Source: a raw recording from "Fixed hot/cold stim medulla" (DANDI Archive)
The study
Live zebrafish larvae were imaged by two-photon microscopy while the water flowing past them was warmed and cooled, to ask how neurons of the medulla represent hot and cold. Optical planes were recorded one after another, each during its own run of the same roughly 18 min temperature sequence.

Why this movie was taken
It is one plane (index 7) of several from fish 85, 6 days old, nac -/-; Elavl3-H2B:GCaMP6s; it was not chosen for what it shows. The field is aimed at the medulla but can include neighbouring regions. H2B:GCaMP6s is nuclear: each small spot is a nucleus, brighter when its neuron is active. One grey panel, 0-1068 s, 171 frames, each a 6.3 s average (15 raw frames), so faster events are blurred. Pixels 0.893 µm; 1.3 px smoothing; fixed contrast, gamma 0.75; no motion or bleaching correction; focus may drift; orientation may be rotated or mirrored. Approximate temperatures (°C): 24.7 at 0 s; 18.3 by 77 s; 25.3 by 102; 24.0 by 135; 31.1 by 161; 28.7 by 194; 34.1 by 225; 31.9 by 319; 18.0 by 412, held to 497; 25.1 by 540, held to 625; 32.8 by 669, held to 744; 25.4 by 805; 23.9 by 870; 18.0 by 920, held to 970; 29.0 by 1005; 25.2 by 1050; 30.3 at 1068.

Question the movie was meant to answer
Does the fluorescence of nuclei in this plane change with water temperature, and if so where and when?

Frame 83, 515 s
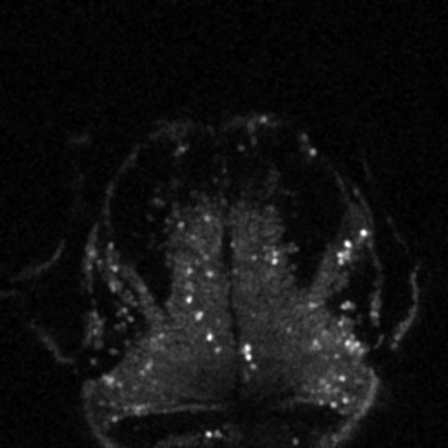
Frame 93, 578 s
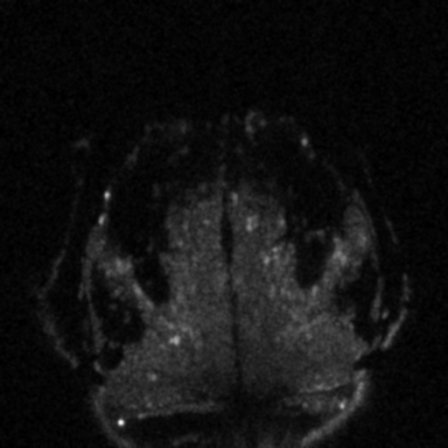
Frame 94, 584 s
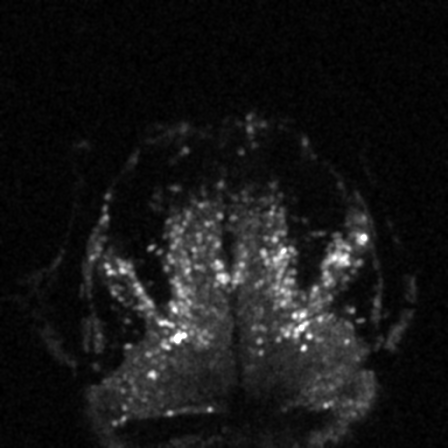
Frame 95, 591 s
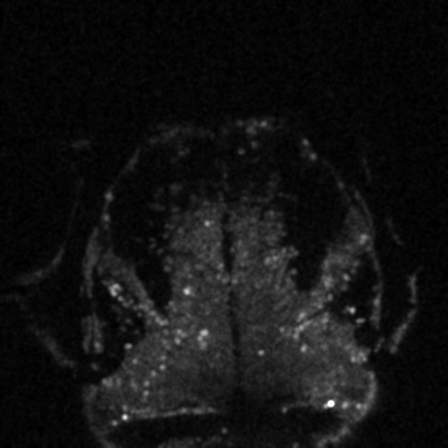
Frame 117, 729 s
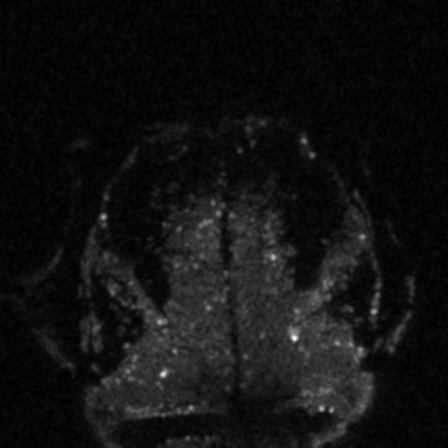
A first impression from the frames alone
Midline groups behave differently on the two sides: one flashes with cold-hold surges, the other emerges late and outlasts the cold. Seen: at 484 s a compact cluster on one side of the midline is strongly active while the opposite side is faint. By 515 s it has faded and a small chain on the opposite side is bright. In the second cold hold that chain emerges by 942 s, both sides are bright in the 961 s surge, and only the chain remains distinct at 974-980 s. The same side also glows at 88 s, in rewarming, and at 1068 s, in a warm burst. Inference: one group may be phasic and tied to arousal or swimming, while its neighbour holds a slow or lateralised state. Left-right state circuits are known in the larval hindbrain, but this plane cannot identify one. The two groups may instead be different cell types, made to look lateralised by a tilted plane.

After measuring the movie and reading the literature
Left hindbrain bursts, right midline cells linger
In one imaging plane of one fish, cold-water bursts of hindbrain activity were strongest in a cluster left of the midline, and after three of the four bursts a few cells just right of the midline lit up and stayed bright for tens of seconds; some warm bursts instead lit other cells on the right, so neither side has one fixed behaviour.

The tests that would decide the cause could not be run: no tail or eye record, no adjacent plane, and no right-favouring burst in the cold. Everything below is from one plane of one fish.

What is seen is clear. Cooling excites much of this hindbrain plane, with short bursts on top. Six nuclei left of the midline flash at about 75, 484, 924 and 961 s, mostly for 6-25 s. A short chain just right of the midline rises after three of those four bursts and remains bright for tens of seconds; at the fourth it was already active. After the one large left burst in warm water, at 264 s, it does almost nothing.

The chain is not simply a cold sensor: it is nearly silent on the early cold plateau and, in the second hold, rises before rewarming. A leaky sum of four phasic left nuclei predicts it at r=0.77, beyond any of 156 time-shifted controls, and predicts each left-out cold episode at 0.77-0.80. An earlier 0.86 was inflated by left nuclei that are themselves sustained. This is an ordering in time, not evidence that one group drives the other.

A fixed division of labour, left phasic and right slow, is not what the plane shows. Some left nuclei outlast the surge. Right nuclei near the mirror positions burst in warm water: all five picked at 653 s fire again at 1068 s, and none at 75, 484 or 924 s. Of eight left nuclei picked at 484 s, five, five and seven fire in the other cold bursts but one at 653 and one at 1068 s.

That pattern fits cells recruited side by side according to the burst, as turn- or gaze-related cells are. But all four cold bursts favour left and all four right-favouring bursts are warm, so cold-type and warm-type cells caught unequally by a slightly tilted plane fit nearly as well. Shuffling side labels gives nominal p<0.05 in four of fourteen events, and only one survives correction. In other planes of the fish a left bias in the cold is absent or confounded by brightness. I put the side-by-burst account at about 45% and the cell-type or tilt account at about 38%.

The nearest known work is the turning region whose clusters activate with turns and decay over seconds, with longer persistence in cold; related gaze-linked populations are known. What remains as new is a slow chain opposite the cold bursts, with the source paper not located: a modest case of a known kind.

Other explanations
1. Different cell types (cold-burst, warm-burst and sustained cells) unequally sampled on the two sides by a tilted or asymmetric plane, about 38%. For: side and temperature are confounded; the groups lie at different distances from the midline; no left copy of the chain; right baseline about 17% dimmer (0.068 vs 0.082); sustained nuclei also occur on the left. Against: near-mirror right nuclei exist, detected nuclei are similar in number (24 vs 22), and dimming is too small for the roughly 2- to 6-fold burst difference. This rival could account for most of the finding.

2. Rewarming or cold-off response of the chain, about 8%. For: two of three rises run into rewarming (77 and 497 s), and a bilateral set at y 310-321 does fire then. Against: in hold 2 the chain rises before 970 s.

3. Slow cold response of the chain, not linked to bursts, about 4%. For: cold level alone gives r=0.67. Against: near silence through the 400-450 s plateau.

4. Focus drift, about 3%. For: temperature-linked shifts; a local patch comparison gave low correlations (0.06-0.73) and cannot exclude z motion; the right chain correlates 0.33 with y shift and -0.53 with x shift. Against: the changes are confined to a few nuclei while neighbours in the same frame stay dark or behave otherwise; edge structure is stable (0.67-0.91).

5. Slow indicator decay in the cold, about 2%. Against: nearby left nuclei fall faster in the same frames and the chain keeps rising after the left peak.

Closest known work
Nearest opened: PMC4841782 (passages), anterior rhombencephalic turning region. Ipsilateral clusters activate with turns, peak about 2 s later, decay over 5-10 s; the contralateral side falls. Same: side-by-event recruitment and slow decay. Differs: no thermal sequence; here the slow cells are opposite the burst, peak about 12-40 s later, and are not identified. What is left as new is only this delayed opposite-side chain after cold bursts, in one plane.

PMC10171858 (opened, passages): the same region at 18-33 °C; persistence is longer in cold. Differs: constant temperatures, spontaneous alternation.

PMC8456632 (opened, passages): turn-direction persistence is longer in cold; behaviour only.

PMC5608914 (opened, passages): antiphase hindbrain population linked to gaze (period about 20 s), burst neurons in rhombomeres 4-6 and a position integrator further caudal. Same: burst and holding populations. Differs: gaze measured, no cold.

PMC3674334 (opened, passages): left/right optomotor activity segregates in the hindbrain, including inferior olive. Differs: visual drive, no delay.

PMC12803470 (not opened; abstract): hidden-state models of turning.

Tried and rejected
Chain-like cells over the whole field: only the 3 seed nuclei exceed r=0.8; in the midline zone one more right and one left cell exceed 0.6. A "late-cold" criterion finds cells on both sides (z7: 9 left, 10 right; z3: 6 and 5; z12: 1; z17: 0; fish 88: 4 and 2), so late cells as such are not one-sided. Factorisation separated a right-burst component (frames 35, 104-106, 165, 171) from a late-cold component that mixes the chain with left nuclei, so it does not isolate the chain. Per-event side test: 1 of 14 survives correction. The zone's raw left-right correlation is 0.65, so the sides are not opposed. The r=0.86 fit was inflated by sustained left nuclei; 0.77 without them. Cells lagging the left zone by 2 or more frames with r>0.6: one in z7 (a chain cell) and two in z12, both on the left. Left cold bias in z12 not counted: right baseline 0.038 vs 0.091; in z17, scaled to baseline, the cold bias disappears (0.80 left, 0.92 right), and in z3 it is slightly right (0.62, 0.79). Automatic midline in z17 was wrong and not used. A check failed and was rerun as a check.

Projection, averaging, excerpting: no z projection was made, but one optical plane is an excerpt in depth and could by itself create the side difference. The 6.3 s average hides burst timing and may merge several bursts; it cannot make a rise lasting 12-25 s. Smoothing of 1.3 px may mix touching nuclei, not groups about 30 px apart. Display gamma was inverted before measuring.

